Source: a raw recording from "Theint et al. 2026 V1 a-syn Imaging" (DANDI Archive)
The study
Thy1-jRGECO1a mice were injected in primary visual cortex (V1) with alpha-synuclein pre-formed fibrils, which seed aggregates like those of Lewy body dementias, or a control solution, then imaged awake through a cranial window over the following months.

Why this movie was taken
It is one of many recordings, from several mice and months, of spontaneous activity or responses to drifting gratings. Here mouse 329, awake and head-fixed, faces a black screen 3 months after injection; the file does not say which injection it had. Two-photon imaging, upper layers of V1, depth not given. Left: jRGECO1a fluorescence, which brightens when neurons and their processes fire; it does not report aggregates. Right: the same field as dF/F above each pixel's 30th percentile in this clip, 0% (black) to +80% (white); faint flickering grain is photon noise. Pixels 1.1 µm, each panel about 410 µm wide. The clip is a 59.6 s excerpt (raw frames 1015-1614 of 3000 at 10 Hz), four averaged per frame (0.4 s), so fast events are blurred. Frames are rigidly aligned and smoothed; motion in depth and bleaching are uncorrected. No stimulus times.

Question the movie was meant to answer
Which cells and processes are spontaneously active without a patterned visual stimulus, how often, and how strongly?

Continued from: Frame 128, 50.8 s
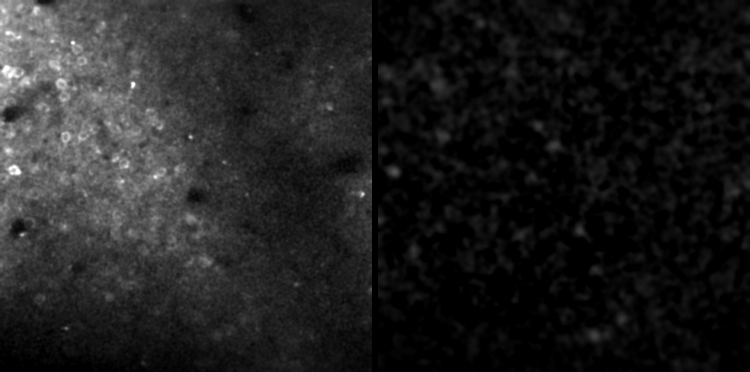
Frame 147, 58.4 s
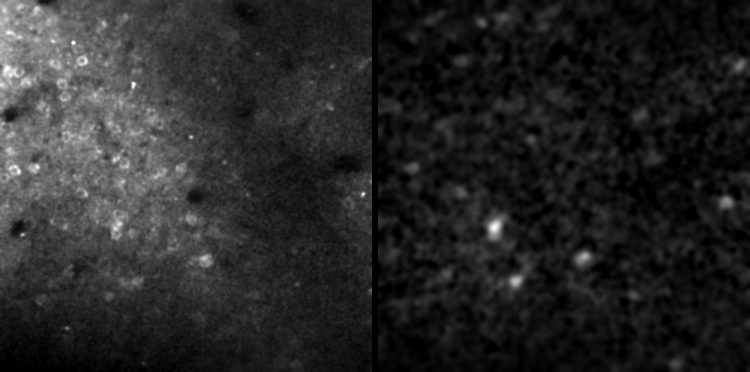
The cortex recruits a scattered group, falls into a deep quiet, then recruits some of the same neurons again. At 51.2 s, with the mesh still dark, the strongly labelled edge neuron and an upper well-labelled neuron fire strongly and a lower-tissue neuron follows through 51.6 s. At 52.0 s the mesh rises and several somata light, the strongest in the lower well-labelled region. All of this is gone by 52.8 s, when mesh and somata are nearly silent.

That lower source then bursts repeatedly. It is modest at 53.2 s while other cells take over, strong at 53.6 s, quiet at 54.4 s, and starts again at 57.6 s over a dark mesh before peaking, two-lobed, at 58.0–58.4 s as the mesh returns. A neuron below it, bright at 52.0 s, also returns at 58.4 s, as does a weaker cell in dimmer tissue. A cell well below the central vessel brightens at 58.0–58.4 s with its ring visible beforehand, making a burst convincing. Shared input may repeatedly favour these cells, but the lower source leads rather than follows this last rise.

Between surges, mesh and somata are near baseline at 54.4, 56.0 and 57.2 s while resting rings persist, with a weak mesh rise at 54.8 s. The upper neuron of 51.2 s fires again at 56.0 s and is at baseline by 57.2 s, again showing that strong firing needs no field-wide surge.

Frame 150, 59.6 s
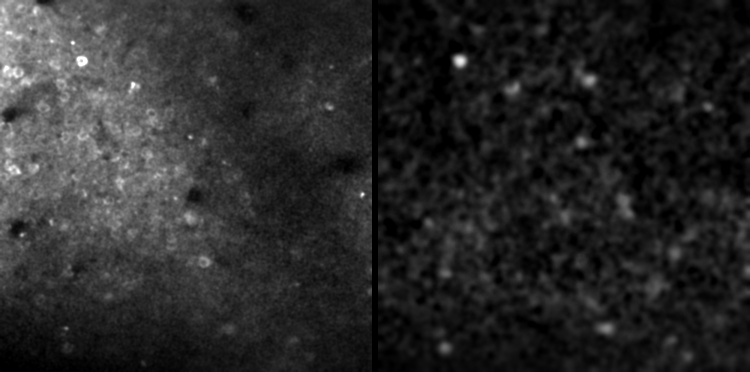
The cortex drops from the 58.4 s rise into near-silence within 0.4 s, then recruits a different set while one neuron's burst spans both phases. The upper ring neuron begins to brighten at 58.8 s as the mesh darkens, becomes intense at 59.2 s and stays bright at 59.6 s. Its ring was sharp beforehand, so repeated spikes are the likeliest cause, beginning without population drive. It sits where the long bursts near 6, 14 and 44 s arose, which makes it an intermittently excitable cell.

The two-lobed source and the neuron below it leave residues at 58.8 s, as clearance predicts, and sink toward their dim resting shapes. The cell well below the central vessel fades with its ring still visible, making ended firing credible.

As the mesh returns at 59.2 s, two cells in dimmer tissue rise and persist, fitting shared input. One of them is the cell that burst with the mesh at 18.8, 20.4, 26.8 and 41–43 s. A curved source, ring-like beside a static punctum, changes shape by 59.6 s, when the fine structure of the tissue also matches its usual state less well, so a small displacement makes it less certain.

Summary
Upper-layer V1 works here as a recurrent excitatory network. Pyramidal neurons fire sparse bursts, calcium binds jRGECO1a in somata and processes, and fluorescence falls within a frame or two once firing stops, as expected from a half-decay of 0.11–0.18 s [PMC6181368]. For 59.6 s, activity alternated between rises in the dendrite-and-axon mesh and near-silent lulls, deepest around 9.6–10.0, 16.0, 20.0, 48.0–48.8 and 52.8 s. The largest rise was at 20.8–22.8 s; others came near 5.2, 16.8, 28.8, 32.4, 36.0, 43.2 and 50.0 s, each with a scattered, changing subset of neurons. The mesh swung by roughly −12% to +25%, in similar proportion in bright and dim tissue, while static puncta did not brighten with it. That excludes changing illumination and fits coherent neuropil activity, which in V1 spans at least 200 µm [PMC5519560], probably through shared input or arousal. Some neurons returned often: the upper ring neuron fired near 1, 4, 6, 13–15, 21–23, 27, 34, 36, 43–47 and 59 s. Others fired strongly during lulls, including the edge neuron at 10.0, 49.2 and 51.2 s, the ring by the lower-left vessel at 39.2 s and an upper neuron at 51.2 and 56.0 s. Resting rings usually stayed in place, and sudden losses such as those at 17.6, 28.0 and 50.8 s match normal clearance. Displacement is best supported near 6.0–6.8 and 22.4 s, when several static puncta dimmed.

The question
The movie answers it partly. Scattered somata across the well-labelled region and the dimmer tissue are spontaneously active, typically about three clear sources per 0.4 s frame, none in the quietest and up to nearly twenty in the widest rises. The best-supported repeaters give roughly seven to thirteen episodes in the minute; many others appear once. Several saturate the +80% scale, so their true strength is only bounded from below, and frequent firing also raises the baseline and hides part of the response. Thin processes light with some somata (24.0, 32.4 s), but their sources are unproven. Residual displacement, 0.4 s averaging and uneven labelling keep these rates approximate. The movie cannot show any effect of alpha-synuclein.

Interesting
First, the strongly labelled edge neuron and a lower-tissue neuron about 285 µm away tend to fire together, often with little mesh (7.6, 11.2, 46 and 51.2 s). Their local-background-corrected traces correlate at about 0.53, above every circular shift tried, and in both halves of the clip. They may share an input separate from the one driving the mesh. The upper ring neuron and a dimmer-tissue cell about 145 µm away also correlate (about 0.48), but removing the mesh cuts this to about 0.22, so common drive may explain most of it. Confidence is low to moderate because the pairs were chosen after looking; test over the full recording.

Second, the upper ring neuron looks filled at its brightest moments (20.8, 44 and 59.2 s) and regains a dark centre as it dims (21.6, 59.6 s). The raw display is saturated there, and the sensor carries a nuclear export signal, with no nuclear filling reported in these lines [PMC6181368], so saturation and blur are likelier than nuclear calcium. Confidence is moderate; test with unsaturated volumetric imaging and a nuclear marker.

Third, several tiny bright puncta persist in surge and lull alike. They may be sensor trapped in lysosomes, where jRGECO1a accumulates and stops responding [PMC4846379], or lipofuscin. Confidence is moderate that they are largely calcium-independent, low on identity. Test with spectral imaging and lysosomal staining, comparing injected and control mice.

